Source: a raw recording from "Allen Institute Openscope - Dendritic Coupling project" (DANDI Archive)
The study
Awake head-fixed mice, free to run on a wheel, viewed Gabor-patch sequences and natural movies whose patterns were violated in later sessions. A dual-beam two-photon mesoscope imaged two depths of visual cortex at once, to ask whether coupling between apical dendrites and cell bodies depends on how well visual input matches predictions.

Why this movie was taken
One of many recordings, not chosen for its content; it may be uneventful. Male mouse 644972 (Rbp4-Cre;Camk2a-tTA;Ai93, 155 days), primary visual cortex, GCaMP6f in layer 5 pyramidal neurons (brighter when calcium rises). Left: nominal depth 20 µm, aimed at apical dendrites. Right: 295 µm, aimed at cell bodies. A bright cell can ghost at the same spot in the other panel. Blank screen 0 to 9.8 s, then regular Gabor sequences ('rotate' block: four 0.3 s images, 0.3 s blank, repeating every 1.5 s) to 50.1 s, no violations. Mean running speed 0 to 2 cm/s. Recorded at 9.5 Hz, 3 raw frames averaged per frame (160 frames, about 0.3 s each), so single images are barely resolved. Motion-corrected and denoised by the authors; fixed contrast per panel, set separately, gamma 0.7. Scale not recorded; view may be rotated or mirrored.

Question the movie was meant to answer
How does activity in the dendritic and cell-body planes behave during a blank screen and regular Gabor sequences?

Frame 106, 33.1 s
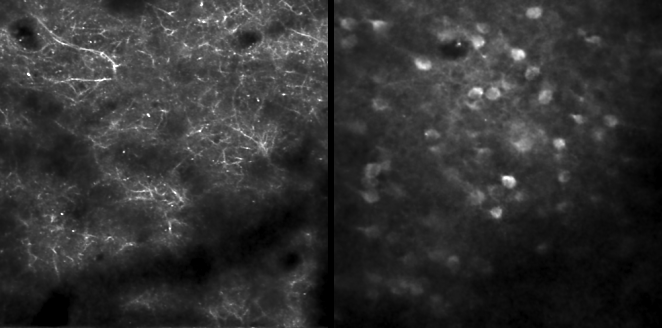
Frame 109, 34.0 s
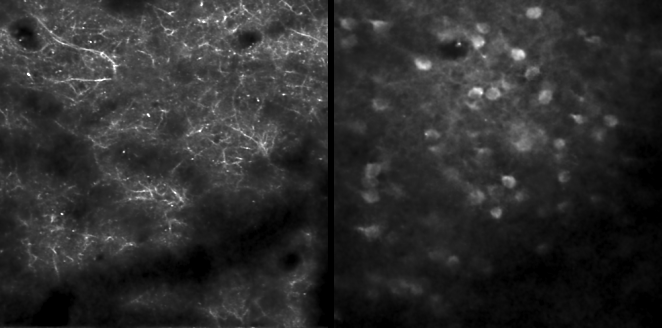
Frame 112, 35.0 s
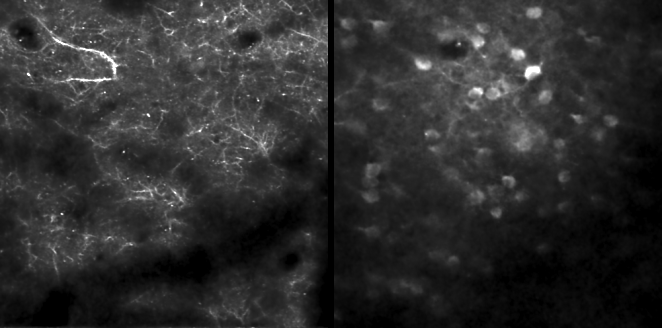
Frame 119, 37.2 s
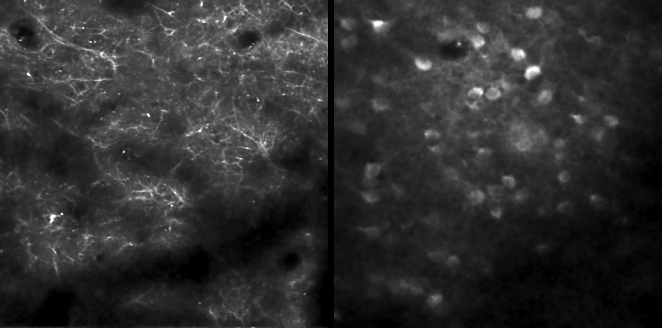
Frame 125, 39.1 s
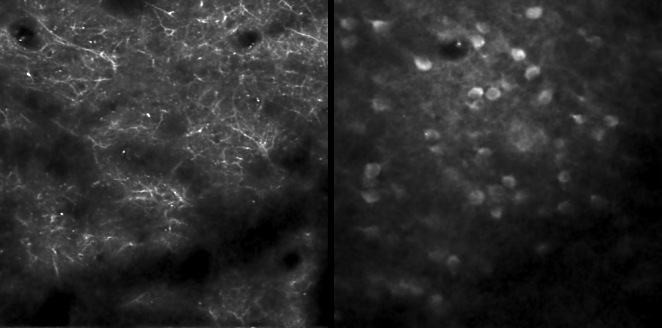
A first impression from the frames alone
A diffuse signal surrounds one deep soma for about 8-10 s after its burst, far longer than other transients. Seen: at 28.0-29.9 s the cell is a modest ring. It brightens at 31.2 s. From 32.8-33.1 s a broad, textured haze, wider than the soma, replaces the ring and persists at 34.0, 35.0, 35.6, 37.2, 38.4, 39.1 and 40.0 s. It recedes by 41.3-41.9 s, and the ring is clear again by 42.9 s. Neighbouring somata keep their sharpness, so a whole-field focus shift is unlikely. Earlier notes recorded only the brief 31.5 s burst. Established: single GCaMP6f bursts elsewhere in this movie decay in one to a few seconds. Inference: possibly tonic firing of an out-of-focus cell, a long plateau in a local dendritic cluster, or a slow neuropil rise around one cell. Locally altered denoising is also possible.

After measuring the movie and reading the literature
Blurred neighbour, not one cell's lingering glow
A soft glow that seems to linger around one deep brain cell after it fires mostly comes from a separate, blurry source beside it, possibly an out-of-focus neighbouring cell active several times in a row.

Two tests the cause needs, a z-stack and undenoised frames, could not be run. What can be tested is whether one layer 5 soma is followed by its own long diffuse signal after its burst at 31.5 s. The glow is real, but mostly not that soma's.

From about 32 to 41 s a broad patch brightens in the deep plane. Fitted apart from the soma it reaches 148 units at 35.0 s against a quiet SD of 5.5 and stays above half height for 4.7 s, similar in 36 of 36 template choices. Registration and sharpness show no focus or motion event.

Three facts separate it from the soma. Place: with soma and upper cell masked, 5 of 5 bumps centre at y 132-139, not the soma's 145, and at 33-37 s the patch is about twice as wide as in-focus cells. Timing: at 3 of those bumps (0.6, 35.0, 42.2 s) the soma does not burst. Comparison: in 2 of 2 other sessions the same soma bursts, and seconds later the patch holds under 1% of its peak, against 24% here.

Evidence against full separation: the haze starts weakly with the burst, two other bumps coincide with other activity, and quiet-frame regression finds shared signal.

I infer, at about 58%, an out-of-focus soma firing a train of transients. Apparent decays (0.9-2.4 s) mostly match sharp cells (0.7-2.3 s). The patch outlasts 13 of 13 measured main-movie somata, but bright sources in another mouse last up to 8 s. Against pure blur, the patch has fine texture (SD 18.9 versus 8.6 for a smooth patch and 9.9 when quiet) that partly recurs at 42 s. In-focus processes, about 30%, remain a serious rival; a beaded process lights beside the patch as the cell at (198,71) bursts.

Processing: averaging three raw frames adds only about 0.3 s of blur and cannot make seconds-long haze. The authors' denoising could shape texture or spread but would not naturally create an offset, recurring source. A section blurred in depth is itself enough to produce the appearance. The 50 s excerpt hides how often it recurs.

The record does not mention the event and no source paper was found. Contamination from axially adjacent cells is standard knowledge (PMC8815790; PMC5823956), and the sister dataset subtracts and demixes such signals (PMC10192216). Nothing is left as new beyond another instance: an undemixed trace of this soma would show a false long tail.

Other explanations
1. A local cluster of in-focus or near-focus processes (basal dendrites, axons), including those of the cell at (198,71). About 30%. For: reproducible fine texture; a beaded process lights at 34.4-35.9 s running towards the haze as that cell bursts; after frame 95 the haze residual correlates with that cell at r 0.46. Against: haze rises at 33.1-33.4 s, before that cell, and at 42.2 s with only a small rise there. That cell may feed the 35 s bump.
2. The bursting soma's own slow tail or perisomatic dendrites. About 6%. For: the haze begins with the soma burst (42-43 units at 31.5-31.8 s); the 33.4 s bumps coincide; quiet-frame regression gives a soma coefficient of 0.59; in the other sessions the burst has a halo ratio of 0.13-0.15. Against: the halo lasts only as long as those bursts, the centre is offset, the soma fit falls to 16 of 614 units by 35.3 s.
3. Focus shift or motion. About 2%. Against: stable sharpness and registration; axial motion was not measured directly.
4. Crosstalk from the superficial plane. About 2%. Against: no matching broad source there at 34.7-35.6 or 41.9-42.9 s; its local rise is at 36.2-37.5 s as fine spots.
5. Denoising artefact. About 2% as the whole cause; it could shape texture.
Locomotion as a driver: running bins of 1 and 2 cm/s fall at 30-32.5 and 42.5-45 s; correlation with the haze 0.13; the 42.2 s bump starts before the second bin. Two bouts only, so undecided.

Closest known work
Nearest: PMC8815790 (opened, passages), TUnCaT. Signals from laterally or axially adjacent neurons, axons, dendrites or background give false transients in a neuron's trace; its Fig. 1 caption lists a dendrite, background and a neighbour. Same: an apparent tail on one soma coming from another source. Differs: a method paper, not this line, depth or dataset. Left as new: nothing beyond one more instance.
PMC5823956 (opened, passages), FISSA: with an elongated axial point spread, ROI signals are contaminated from above and below, sometimes by somata. Same mechanism as inferred here; different data.
PMC10192216 (opened, passages): related OpenScope dataset with the same mouse line; applies neuropil subtraction and demixing; nothing on this event.
PMC6974354 (opened, passages): V1 layer 5 with GCaMP6s; warns that spine signals, especially from above the plane, can be misread as local dendritic signals. Differs in structure concerned.
PMC10860604 (opened, passages): sister analysis; nothing relevant in the passages.
PMC10515957 (not opened), maskNMF: demixing dense imaging.

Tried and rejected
Single-trace soma and annulus averages did not separate soma from haze, so NMF, template fits and masked fits replaced them. Regressing the haze on the soma in quiet frames gave a coefficient of 0.59 and over-subtracted the 31.5 s burst; discarded, though it counts for shared signal. Fixed templates drive the soma term to about -30 at 42-43 s, so they are imperfect there; the masked fit at 42.2 s gives the same centre without the soma. An automatic census of wide, slow blobs in six movies missed the known haze (0 hits in the main movie), so its lack of wide hits elsewhere was not used; only its durations of bright sharp peaks were. Against a grid of locations the haze's 4-s mean was only at the 94th percentile, because active somata dominate; not evidence of being exceptional.

